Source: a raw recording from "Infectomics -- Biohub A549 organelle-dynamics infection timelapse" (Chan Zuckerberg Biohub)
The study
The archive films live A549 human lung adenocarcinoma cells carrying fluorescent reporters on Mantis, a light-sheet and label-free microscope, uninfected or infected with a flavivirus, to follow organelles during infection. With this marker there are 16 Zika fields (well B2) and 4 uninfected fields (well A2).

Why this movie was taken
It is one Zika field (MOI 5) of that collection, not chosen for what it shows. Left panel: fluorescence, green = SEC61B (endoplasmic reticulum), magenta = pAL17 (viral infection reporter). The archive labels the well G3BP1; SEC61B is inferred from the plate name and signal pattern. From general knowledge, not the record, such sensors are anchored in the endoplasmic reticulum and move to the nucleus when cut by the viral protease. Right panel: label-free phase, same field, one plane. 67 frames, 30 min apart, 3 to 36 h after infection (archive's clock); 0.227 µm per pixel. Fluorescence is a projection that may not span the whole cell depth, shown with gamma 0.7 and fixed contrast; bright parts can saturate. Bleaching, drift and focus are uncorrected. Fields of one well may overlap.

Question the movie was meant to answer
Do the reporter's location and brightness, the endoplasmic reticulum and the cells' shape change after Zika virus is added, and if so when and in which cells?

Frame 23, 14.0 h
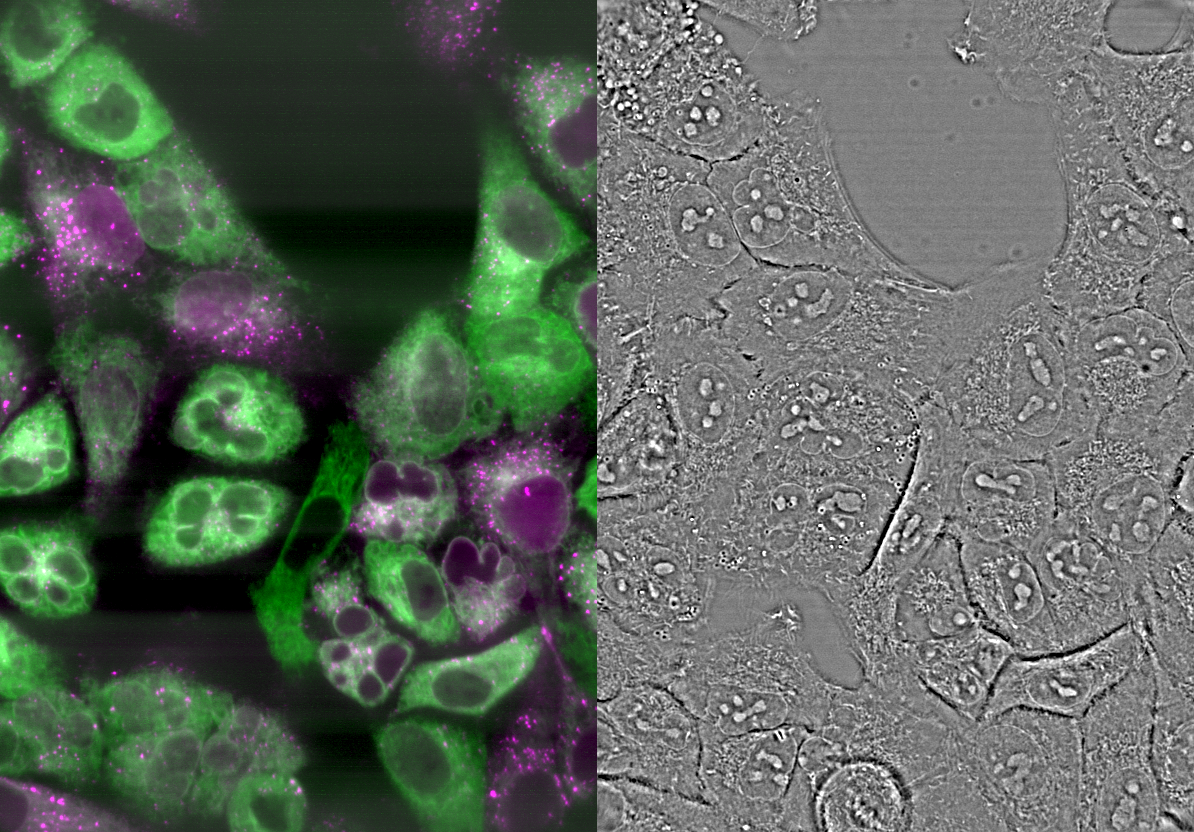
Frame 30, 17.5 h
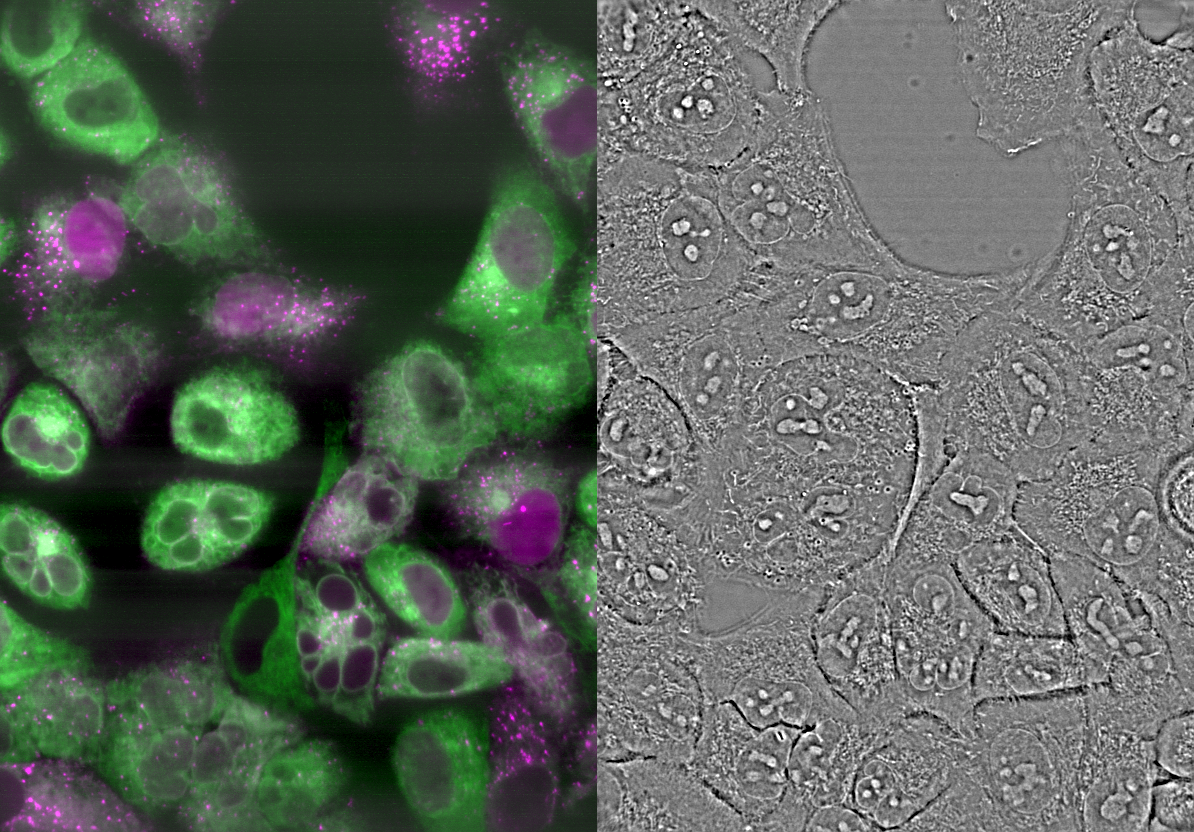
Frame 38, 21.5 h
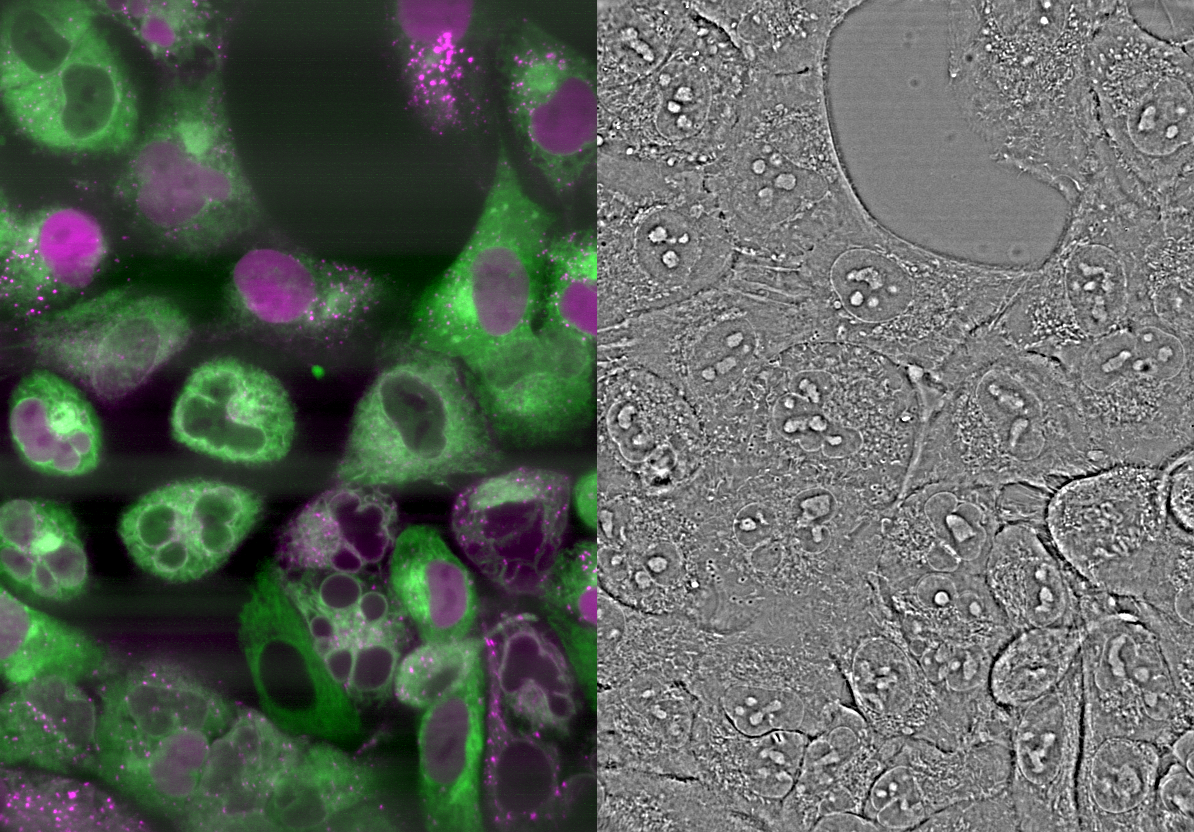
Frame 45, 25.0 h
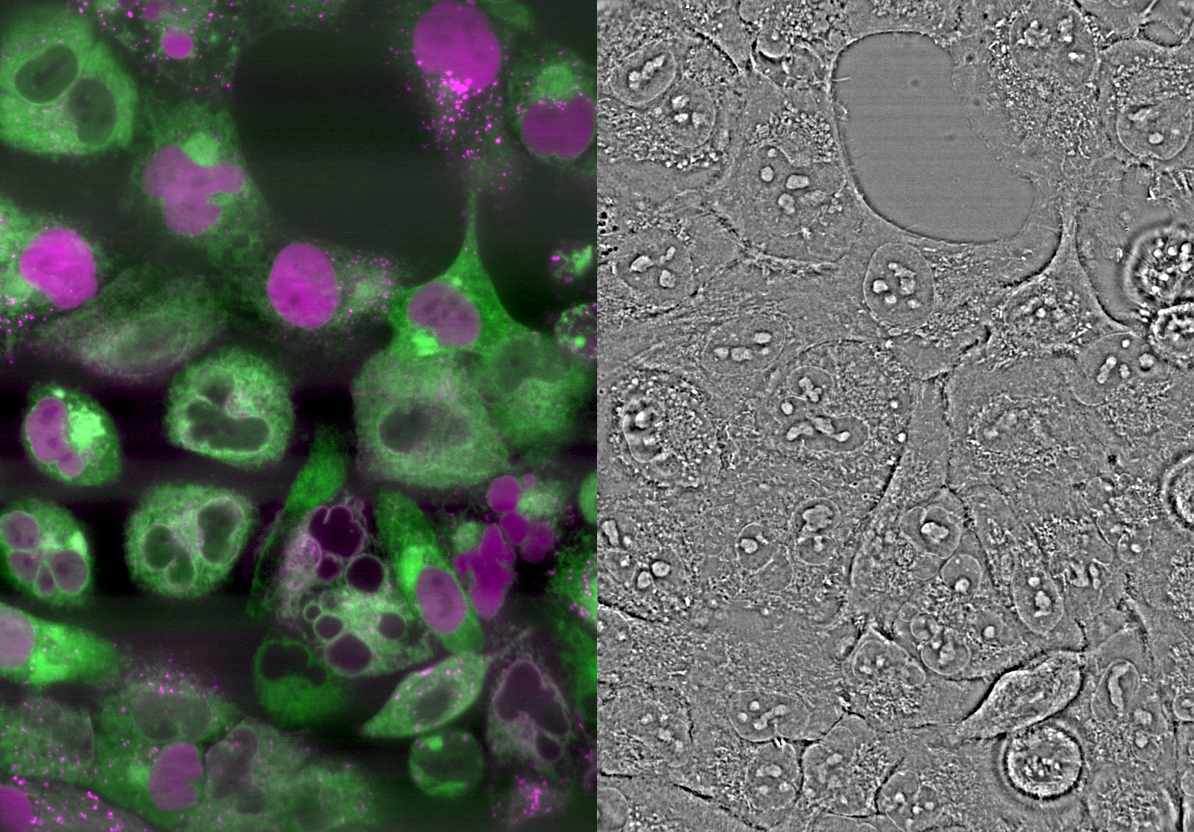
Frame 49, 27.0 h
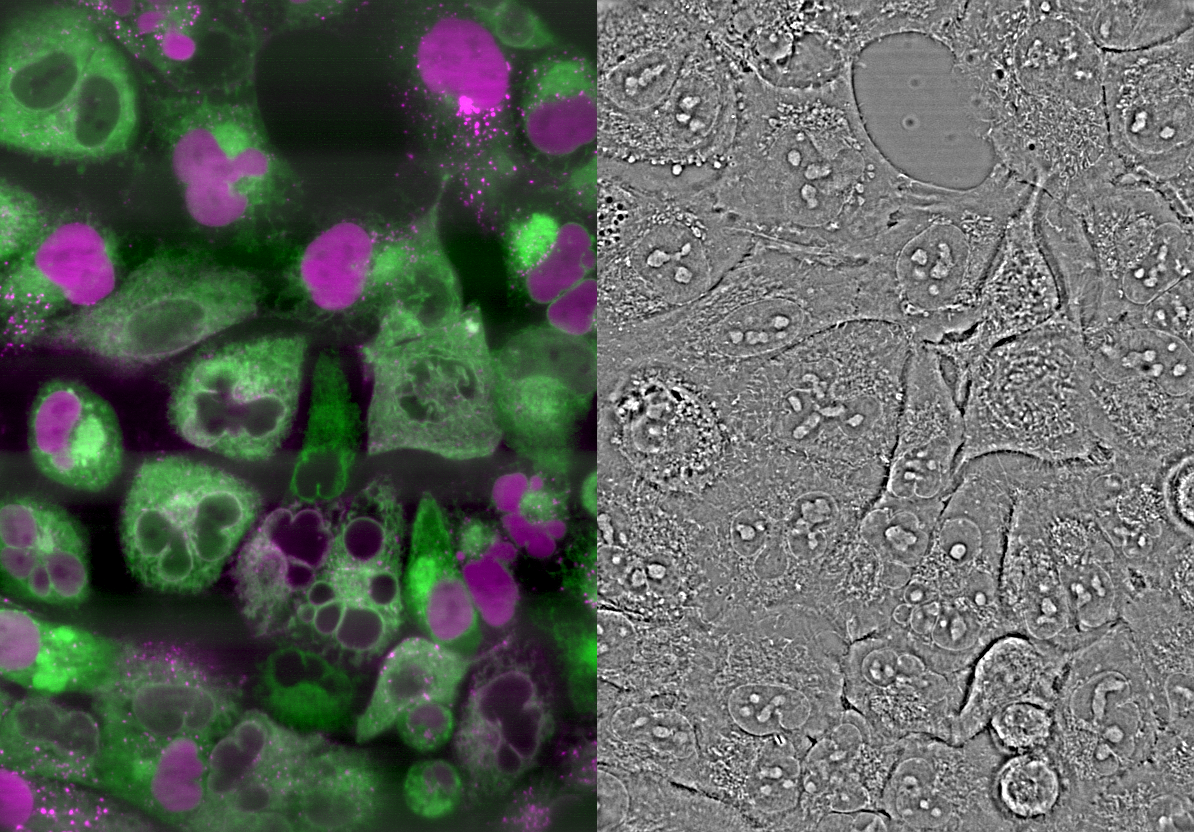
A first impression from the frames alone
Sisters form ER patches together but diverge in reporter and in how the patch ends. Both daughters gather SEC61B between their nuclear lobes from about 13 to 14 h. The upper one then fills its nucleus strongly with pAL17 and breaks its patch into rim clumps at about 28 to 29 h. The lower one has a very compact patch at 20.5 to 24.5 h that shrinks by 25.5 h and is largely gone by 27 h, with only a weak nuclear pAL17 signal. Shared onset fits an inherited state such as infection before division, while later divergence suggests that viral load, reporter amount or host response separated after division. The pairing is visible; the inheritance reading is inference from one pair.

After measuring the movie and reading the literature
Infected sister cells start alike, then drift apart
In one pair of sister cells born during filming of a Zika-infected culture, an infection sensor began shifting toward the nucleus at about the same time, but one sister then ended with about 1.4 to 2.3 times more of it there and rounded up while the other stayed flat and lost most of its dense membrane patch.

The test that would establish inheritance, sisters against random pairs, was not run; nor can viral load be measured here. What follows is one measured pair and six followed by eye.

A cell at the left edge enters mitosis at 5.5 h and gives two daughters by 6.5 h. They look unequal and have lobed nuclei. The pairing is sound.

A shared patch onset at 13-14 h is not established. The lower sister's compact patch appears at about 14.5 h by eye and by a relative measure, but a fixed brightness level shows no onset, and the relative measure also scores a neighbour that looks patch-free. The upper sister carries a saturated cloud from about 8 h.

The reporter is a somewhat better shared event. Relative to green, nuclear magenta leaves the neighbour's range (0.40-0.65) in both sisters at 15.5-16.5 h. The upper then reaches 3-7 and the lower 1.1-2.2. Against this, the lower was also raised just after division, and its absolute nuclear magenta rises lastingly only from 27.5 h. Late absolute values differ 1.4-2.3-fold. Whole-cell magenta is similar until 24.5 h, so reporter amount alone is a weak explanation. Unequal division, nuclear size and cell thickness remain open.

The endings differ as described. The lower patch slides aside and falls below threshold between 24.5 and 26.5 h, with a smaller spot later. The upper breaks into rim clumps at 28-29 h as phase shows vacuoles and rounding. Damage in one and movement out of the projected depth in the other could produce this.

Across four Zika movies of one well, both sisters had patches in 6 of 7 pairs and neither in 1 of 7; two mothers were already positive. Reporter onset agreed within about 1 h in 3 of 3 scorable pairs. Patch onset agreed in 2 of 4, lagged 3-5 h in one and was undatable in the focal pair. The focal divergence did not repeat. Sampled frames of two uninfected fields show no such patches or nuclear fill.

Infection of the mother leads at about 45%; common exposure at MOI 5 is almost as likely, and a cell not seen to be a sibling keeps pace in a check.

The nearest paper opened, PMC10754076, already describes Zika gathering ER into perinuclear compartments from about 16 h. Only the sister comparison and the contrasting endings remain as new.

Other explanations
FOR THE SHARED START
1. Common exposure, cell-cycle phase or position, not inheritance (about 40%). For: many unrelated cells turn on at 15-22 h; the non-sibling in a check keeps pace. Against: some cells, including the lobed neighbour, never turn on by 36 h. Not excluded.
2. Independent infection after division (about 10%). Virus may have remained on the cells. Not excluded.
3. ER geometry around lobed nuclei only (about 5%). For: the neighbour sometimes scores high on the relative patch measure (328-697 px late). Against: by eye it lacks the compact patch, and its nuclear ratio stays flat.

FOR THE LATER DIVERGENCE
a. Reporter amount alone (about 15%). Mean whole-cell magenta, upper and lower: 213 and 279 at 6.5 h, 247 and 235 at 17.5 h, 241 and 214 at 24.5 h. But by 27.5 h it is 258 and 188, so a contribution remains.
b. Unequal partition at division (about 35%). Daughters look unequal at birth; a 003003 pair visibly receives unequal ER at about 21 h.
c. Geometry and nuclear size (about 25%). More lobes dilute the sensor; rounding thickens the projected cell. Against: ratios part by 18.5 h, before rounding at 27.5 h.
d. Viral load or host response (about 25%). Untestable here.

PATCH END: the upper break-up coincides with rounding and may be cell damage; the lower loss may be dispersal or movement out of the projected depth.

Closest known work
Nearest: PMC10754076 (passages opened). Zika concentrates ER in perinuclear main replication compartments in live HeLa cells, rising from 16 h. Same patch type and timing; passages returned do not treat division, sister pairs or late patch loss; other marker and cell line. Left as new: only the sister comparison and the different endings, in 1 measured pair.

PMC9640912 (passages opened): ER-anchored, protease-cut sensor with ER marker in dengue; nuclear signal from about 8 h, rising linearly. No sister comparison in passages returned.

PMC5850402 (passages opened): Zika sensor including A549 lines; nuclear entry from 8-9.5 h; use for mitosis proposed. No sister comparison in passages returned.

PMC5303270 (passages opened): Zika raises centriole-like foci and multipolar spindles in HeLa and CHME-5; fixed cells, no ER patches. Possibly relevant to lobed daughters.

PMC5180086 (not opened): Zika and abnormal mitosis in neural progenitors.

PMC5676043 (not opened): herpes simplex outcome depends on host cell state.

Searches for sister-cell concordance in viral infection returned no direct match.

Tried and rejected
Shared patch onset at 13-14 h: not accepted, because green is clipped in the upper cell, the fixed-level measure shows no onset in the lower cell, and the relative measure also scores the neighbour. The first automatic split mis-cut frame 48 and was replaced with fixed boundaries. Global magenta drift: disfavoured by the neighbour's flat ratio. Sister-versus-random-pair test: not run. A third 002003 pair was not scored because one daughter lies beside other cells at the frame edge; a second 001001 pair was not followed because one daughter leaves the frame.

Could the display have produced this? Projection of limited depth, rounding and saturation could produce or exaggerate the patch endings and brightness differences; gamma was inverted, clipping cannot be. The magenta/green ratio reduces but does not remove out-of-focus ER light over the nucleus.

